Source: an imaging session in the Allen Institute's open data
# Noradrenaline axons and motor cortex through an eighteen-minute reward drought

A mouse was meant to earn water by driving one neuron in its motor cortex. That neuron turned out to fire mainly after the water arrived, too late to earn anything. Rewards came anyway at first, then almost stopped for eighteen minutes, then returned. The cause lay in the equipment and its settings: the image slowly faded past the threshold for earning water.

The accident is informative, because the same patch of cortex held labelled axons from the locus coeruleus, the brainstem nucleus that supplies the cortex with noradrenaline. The axons and 284 neurons around them could be followed together through plenty, scarcity and plenty again. The axons surged with licking, whether or not water came. They also registered the small advances of the water spout. The cortical neurons kept their roles throughout, but responded 60 to 70% more strongly to eight rare rewards, for which the mouse also licked more.

## The circuit and the task

The neurons lay about 200 µm deep, in layer 2/3 of primary motor cortex, in a field half a millimetre wide. They carried a red calcium indicator and were presumably mostly excitatory cells. The axons carried a green indicator, delivered by a virus aimed at the locus coeruleus and restricted to noradrenaline-making cells. Responses below are percentage changes in fluorescence, with standard errors. They report calcium, an indirect measure of firing and, for the axons, of transmitter release. The axons' faint light was pooled across the field and separated from the background, so their percentages compare well with one another but may be off in scale by a third or more.

Each trial began with a tone. Whenever the brightness of one chosen cell, the conditioned neuron, exceeded a threshold, a motorised spout crept towards the head-fixed mouse. Nine steps within ten seconds brought it to the reward position, where a lick released water. In other work with this task, mice raise the conditioned neuron's activity within tens of trials, and most of the spout's travel comes in a burst just before reward (Daie and colleagues, 2026, preprint).

Here a six-month-old female completed 211 trials in 42 minutes and was rewarded on 114. All measurements come from this one session.

## 1. The conditioned neuron followed reward and seldom caused it

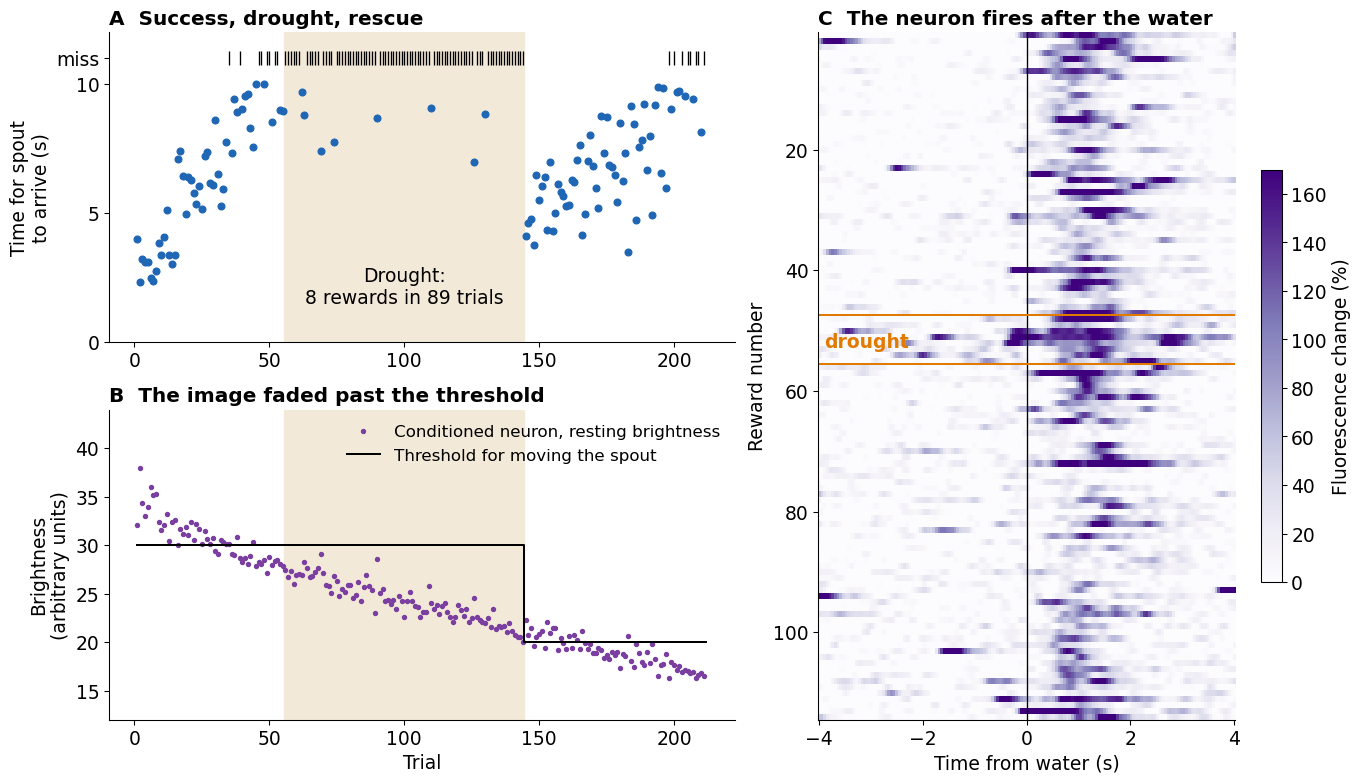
The mouse succeeded on its first 34 trials, on only 8 of the 89 trials from 56 to 144, and then on 53 in a row (panel A). This history tracks the conditioned neuron's resting brightness, which fell by 55% over the session (panel B). The typical neuron dimmed by 39%, and inert fluorescent specks in the tissue by 43%, so the fading was not a loss of firing.

The threshold had been set so low that at first the resting cell moved the spout by itself. The spout slowed as the cell dimmed, and as the experimenter twice reduced the gain, the spout's speed for a given brightness. In the drought it still made about five steps per trial, probably mostly through noise in the measurement. Restoring the gain did not bring the rewards back. Lowering the threshold did so at once, although the fading continued and 8 of the last 14 trials failed.

The neuron was far from silent. It gave a burst within about three seconds after 103 of the 114 rewards, peaking 1.1 s after the water (panel C). Its response around reward was the tenth largest in the field. Yet outside the drought, 77 of the 106 successful trials held no detectable burst before the spout arrived. Only in the drought did success clearly depend on the cell: seven of those eight rewards came within two seconds of a burst.

Evidence of learning is weak. The cell burst 1.5 times per minute of trial time before the drought, 2.0 times during it and 1.4 times afterwards, against 3.9 times per minute at rest before the task. A second measure put the drought rate at 2.8, with no growth from the first half to the second. The rise did not last, and never amounted to control of the spout.

The probable reason is a poor teaching relationship. For the first six minutes water came on every trial whatever the cell did, and once its bursts mattered, successes were too scarce to reinforce them much.

## 2. The noradrenaline axons act together, and surge with licking, with or without water

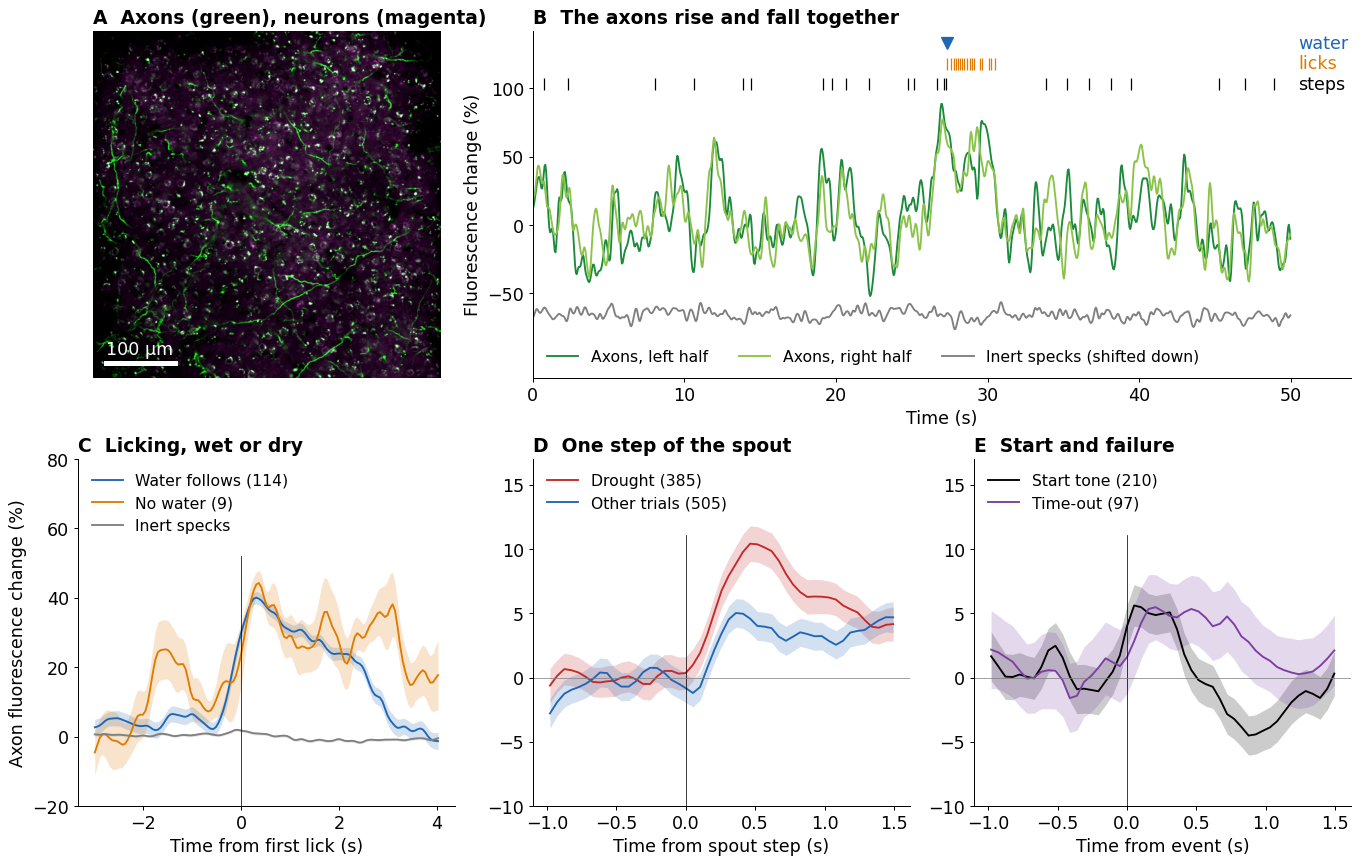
The axons crossed the field as thin branching threads (panel A), and their activity rose and fell in surges lasting about a second (panel B). Axons in the left and right halves of the field had a correlation of 0.86. All 27 clearly measurable stretches of axon brightened around reward. The typical pair correlated at about 0.3 as recorded, and about 0.8 after allowing for measurement noise. Some stretches must be branches of the same cell, so this does not show that the whole nucleus fires in unison. It does suggest that neurons across this patch receive nearly the same noradrenaline signal.

The largest event-linked response came with licking (panel C). The axons began to rise about 0.3 s before the tongue first touched the spout and peaked 40% above their usual level. Water was not required. In the first second of a bout they stood 36 ± 1% above that level on rewarded trials, and 36 ± 4% on nine failed trials in which the mouse licked a dry spout. On 27 trials with a long run of dry licks before the reward, the water added only 7 ± 3 percentage points. About four seconds after reward the axons dipped 5% below their usual level.

Much of their activity had no evident link to the task. Tones, steps, licks and rewards together predicted 17% of its variance in held-out data. Adding small movements of the brain, a rough sign that the animal is moving, raised this to between 30 and 40%, depending on how finely they were measured. Tissue movement is unlikely to have produced the signal optically. The inert specks moved with the same tissue, yet fluctuated by only 3% against the axons' 23%, and did not rise with them.

Noradrenaline axons are known to follow whisking, walking and pupil size, in a way that is coordinated across the cortex (Collins and colleagues, 2023). The simplest reading is that they signal mobilisation for action here too. Expectation may contribute, because the mouse's dry licks came when the spout was close and water was plausible.

## 3. The axons register single steps of the spout

A single step of the spout, about 0.7 mm in the published task, was followed by a rise in the axons that began within about 0.2 s and peaked near 0.5 s (panel D). Over 890 steps taken away from licking, it averaged 6 ± 1%. Step times borrowed from other trials did not reproduce it. It remained at 5% for steps with no burst in the conditioned neuron, so the axons were following the spout's movement and not that cell. The mouse also tended to stir after a step, and discounting the measurable movement removed up to about a third of the response.

The average rise looked twice as large in the drought: 8.9 ± 1.4%, against 4.0 ± 1.9% before and 3.8 ± 1.8% afterwards. But steps typically came 1.7 s apart in the drought and 0.9 s apart otherwise, and closely spaced responses overlap and partly hide one another. Allowing for that overlap, the drought response was 30 to 60% larger, a difference that could be chance.

Other events did no more than a step (panel E). The start of a trial, when the spout withdrew and the tone sounded, gave a rise of 5% that was gone in half a second. The unsignalled moment of failure was followed by a similar but unreliable rise, 3 ± 2%, and no dip. The return of rewards did not shift the axons' average level, which was the same in the twenty trials on either side.

In the published task a pole on the spout reports its approach to the whiskers, so touch, or the sound of the motor, is the likely trigger. Other work shows that locus coeruleus axons in cortex respond to unexpected sensory feedback (Jordan and Keller, 2023). A step might matter more, or startle more, when water has become uncertain, but this session only hints at that.

## 4. The cortex separates licking from drinking, and suppresses many cells during both

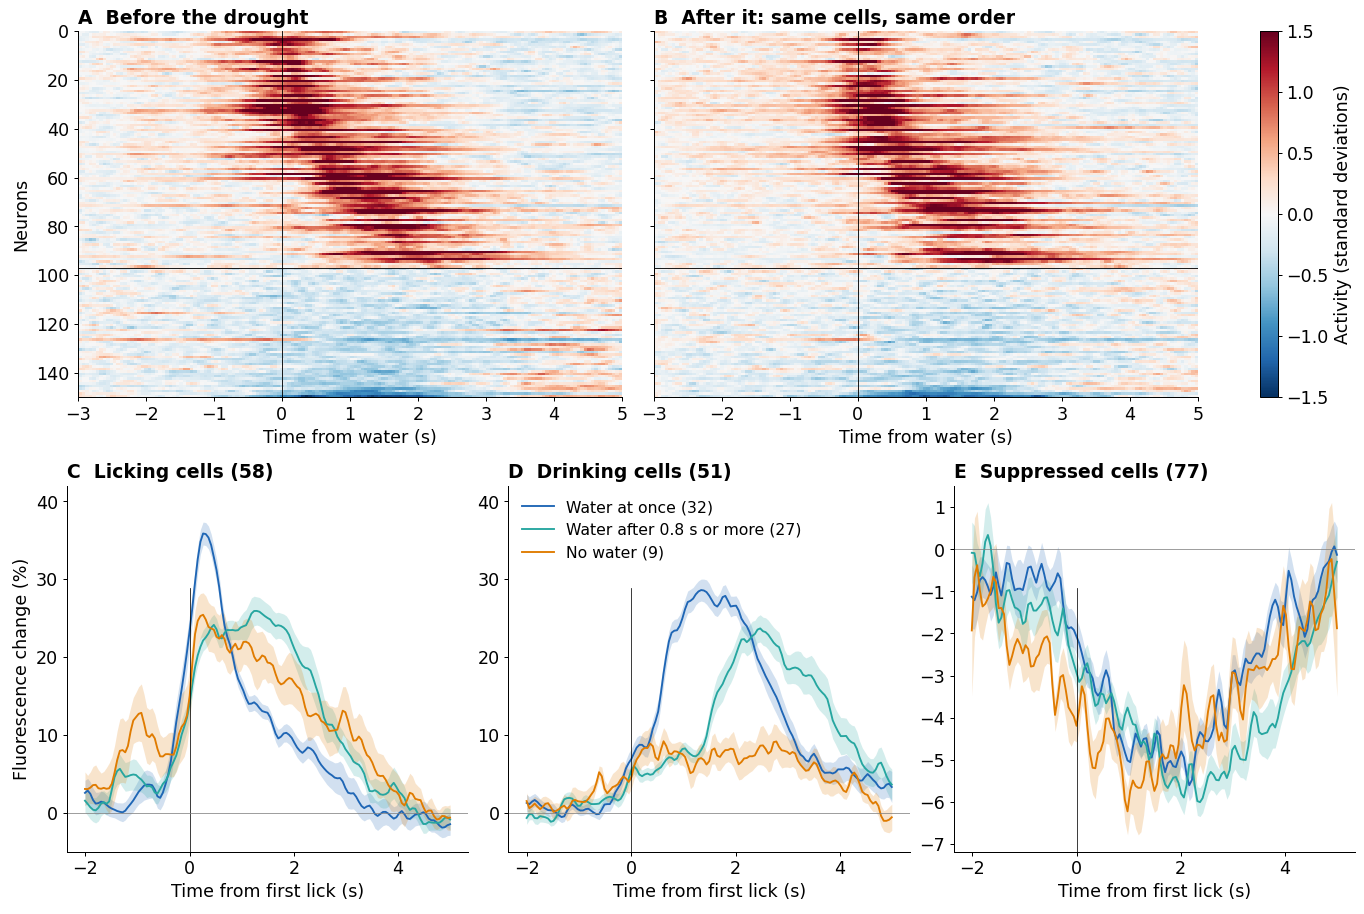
Around reward, 109 of the 284 neurons (38%) were activated and 77 (27%) were suppressed, judged against time-shifted data. The median activated cell brightened by 10%, and the median suppressed cell dimmed by 4%. Suppression is the less certain count: 48 cells (17%) still showed it with no correction for the glow of surrounding tissue. The start of the trial, by contrast, activated only 7 neurons, and the moment of failure none.

The activated cells peaked in sequence over about two seconds (panel A). Dividing the sequence at 0.6 s after the water gives two groups that behave differently, although the boundary between them is gradual.

The 58 early neurons can be called licking cells (panel C). They switched on with the bout, stayed on while the mouse licked a dry spout, and declined soon after water came. They also made up about seven in ten of the few dozen neurons activated by single steps of the spout.

The 51 later neurons can be called drinking cells (panel D). They rose most steeply half a second after water was released, and when the water was late, they were late too. The 27 trials with long dry runs give a direct test, with the cells grouped using only the other trials. From dry licking to drinking, the licking cells fell from 22% to 12%, while the drinking cells rose from 7% to 24%. The conditioned neuron was an extreme drinking cell, with no response to dry licks and a 74% response to water.

The suppressed cells made no such distinction (panel E). They fell by about 5% in wet and dry bouts alike and recovered over the next few seconds.

These patterns probably reflect two phases of mouth movement: reaching for the spout, then taking in and swallowing the water. Drinking cells might equally be responding to the feel or taste of it, so they need not encode reward value. Local inhibition recruited by the active cells is a likely source of the suppression, but was not measured.

## 5. Each neuron kept its role across the drought

Eighteen minutes of near-total failure left this arrangement intact (panels A and B). Across all neurons, responses around reward before and after the drought correlated at 0.93, close to the 0.97 obtained by comparing alternate rewards. Of 97 cells activated before the drought, 95 still responded in the same direction afterwards. Of 53 suppressed cells, 47 did. None reversed significantly, and the typical activated cell's peak moved by only 0.15 s.

This stability held while the image lost about two-fifths of its brightness. It suggests that the sequence belongs to a well-practised act, fixed by the inputs each cell receives. The conditioned neuron was one of these stable cells, and its burst stayed on the wrong side of the reward.

## 6. The same neurons rise and fall with the axons between rewards

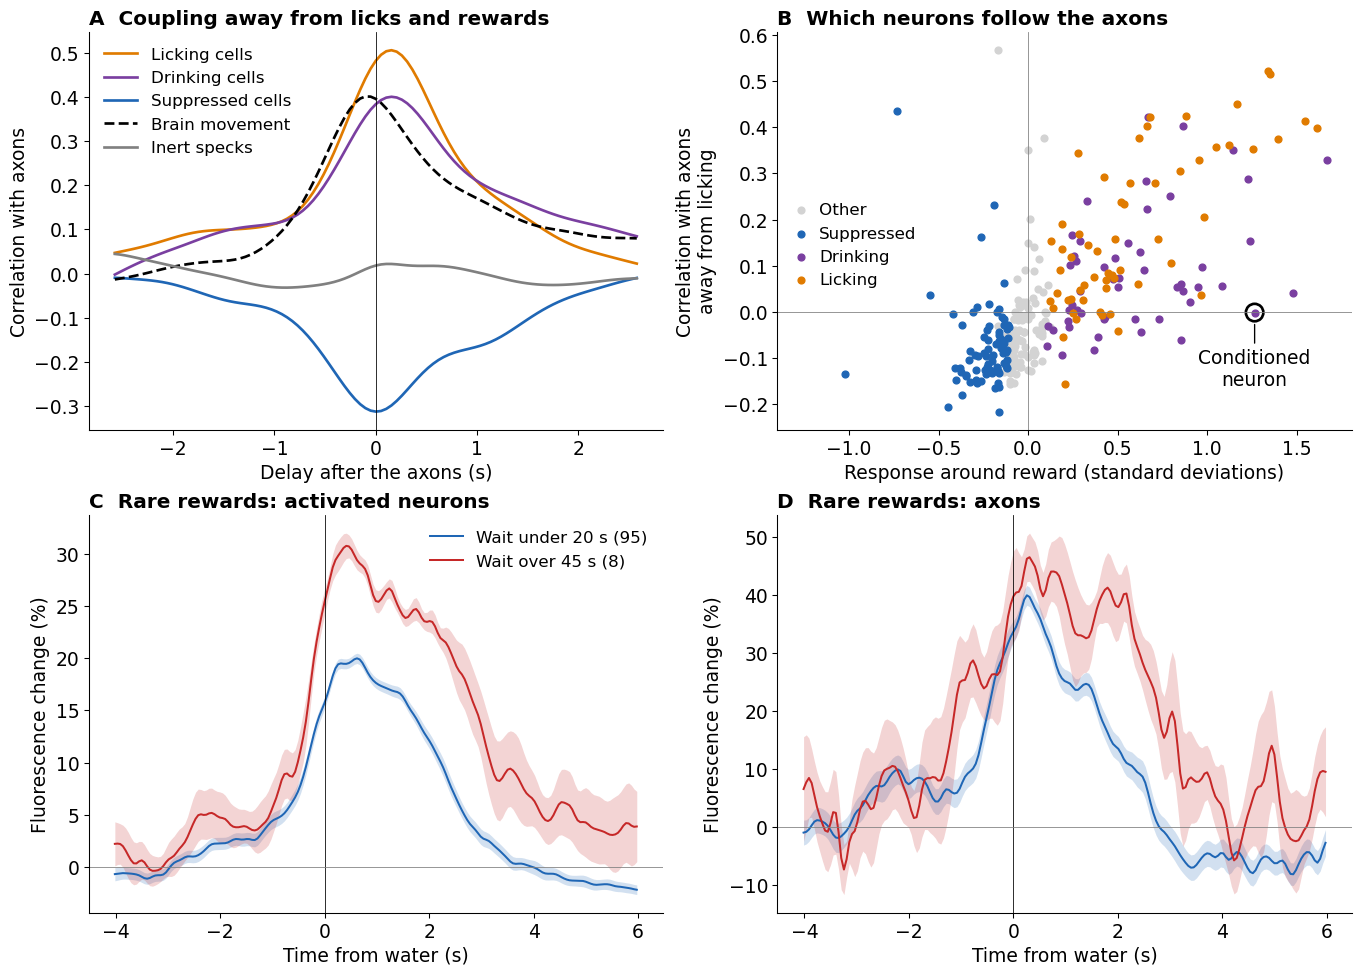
For 24 minutes of the session, mostly in the drought, the mouse was at least three seconds from any recorded lick. Even then, cortex and axons moved together (panel A). The licking cells as a group correlated with the axons at 0.51, the drinking cells at 0.40 and the suppressed cells at −0.31. Individually, 86 neurons rose significantly with the axons and 117 fell, most of them weakly.

A neuron's response around reward predicted its coupling to the axons at these other times, with a rank correlation of 0.70 (panel B). The neurons together predicted 53% of the axons' variance in held-out stretches, whereas brain movement predicted 16 to 29%, depending on the measure. Discounting that movement weakened the coupling by up to a third but left its pattern intact, and omitting the correction for surrounding tissue changed little. The link was loosest among the drinking cells. Nearly half had almost no correlation with the axons, and the conditioned neuron, despite its large response to water, had none.

Neurons close to a visible axon were no more coupled than distant ones. The activated cells lagged the axons by about 0.15 s, but the two indicators differ in speed, so the lag does not establish cause.

A surge in the axons thus accompanies a redistribution of cortical activity, with one set of cells rising and a larger set falling slightly. In deeper layers of motor cortex, movement likewise excites some neurons and suppresses others, and blocking noradrenaline receptors abolishes that division (Schiemann and colleagues, 2015). Noradrenaline could play a similar part here. Alternatively, a shared command for movement or arousal could drive both, including licks that never reached the spout.

## 7. Rare rewards bring a larger version of the usual cortical response

Eight rewards came after a wait of more than 45 s. In the three seconds after them, the activated neurons brightened by 24 ± 1%, against 14% after the 95 rewards that followed a wait of under 20 s (panel C). Measured from the cells' level a few seconds earlier, the two figures were 21% and 13%. The response was larger in 86 of the 109 cells. Its pattern across the population hardly changed (correlation 0.91), and the suppressed cells fell little further than usual. When regular rewards resumed, the amplification disappeared quickly: the first four gave 23%, 25%, 15% and 10%.

The mouse also licked more for rare rewards, 14 times in three seconds against 10. Ordinary rewards with similarly vigorous licking gave 17%, so licking could explain a third to a half of the effect, and the remainder was not significant when measured from the earlier level. The water valve was set to open slightly longer from partway through the drought, but ordinary rewards gave the same response before and after. The amplification began just before the water, so it may reflect the spout's long-awaited arrival as much as the drink. Seven of the eight rewards followed a burst in the conditioned neuron, so they may also have caught the cortex at an already active moment.

The axons changed in the same direction, averaging 36% against 20% (panel D). Their initial peak differed little, and they mainly stayed active for longer. This result is less secure than the cortical one. It fell short of significance when each response was measured from its own preceding baseline, and ordinary rewards late in the session, when the spout was slowing again, gave 29%.

Cortex-projecting locus coeruleus neurons are reported to carry reward prediction errors, the difference between what was received and what was expected (Su and colleagues, 2026). The longer response to rare rewards fits that account. The full response to dry licking suggests that such an error is not all these axons carry. The missing dip at failure says little, because nothing marked that moment for the mouse.

## What this suggests

In this mouse, a shared noradrenaline signal accompanied action and the movements of the spout, while the cortex around it distinguished the stages of getting a drink. Rare rewards brought larger cortical responses without reassigning the neurons. Whether scarcity also made the axons more responsive is less certain.

If noradrenaline helps to reinforce cells that were active just before a surge, the conditioned neuron was poorly placed. On average the axons peaked about 0.7 s before it did, although they were still at more than half their peak during its burst. Larger axon responses did not predict more activity in that neuron on the next trial (rank correlation 0.10, not significant). It is a guess, but a testable one, that neurons which already fire as the axons begin to surge would be easier to condition than one that waits for the water.

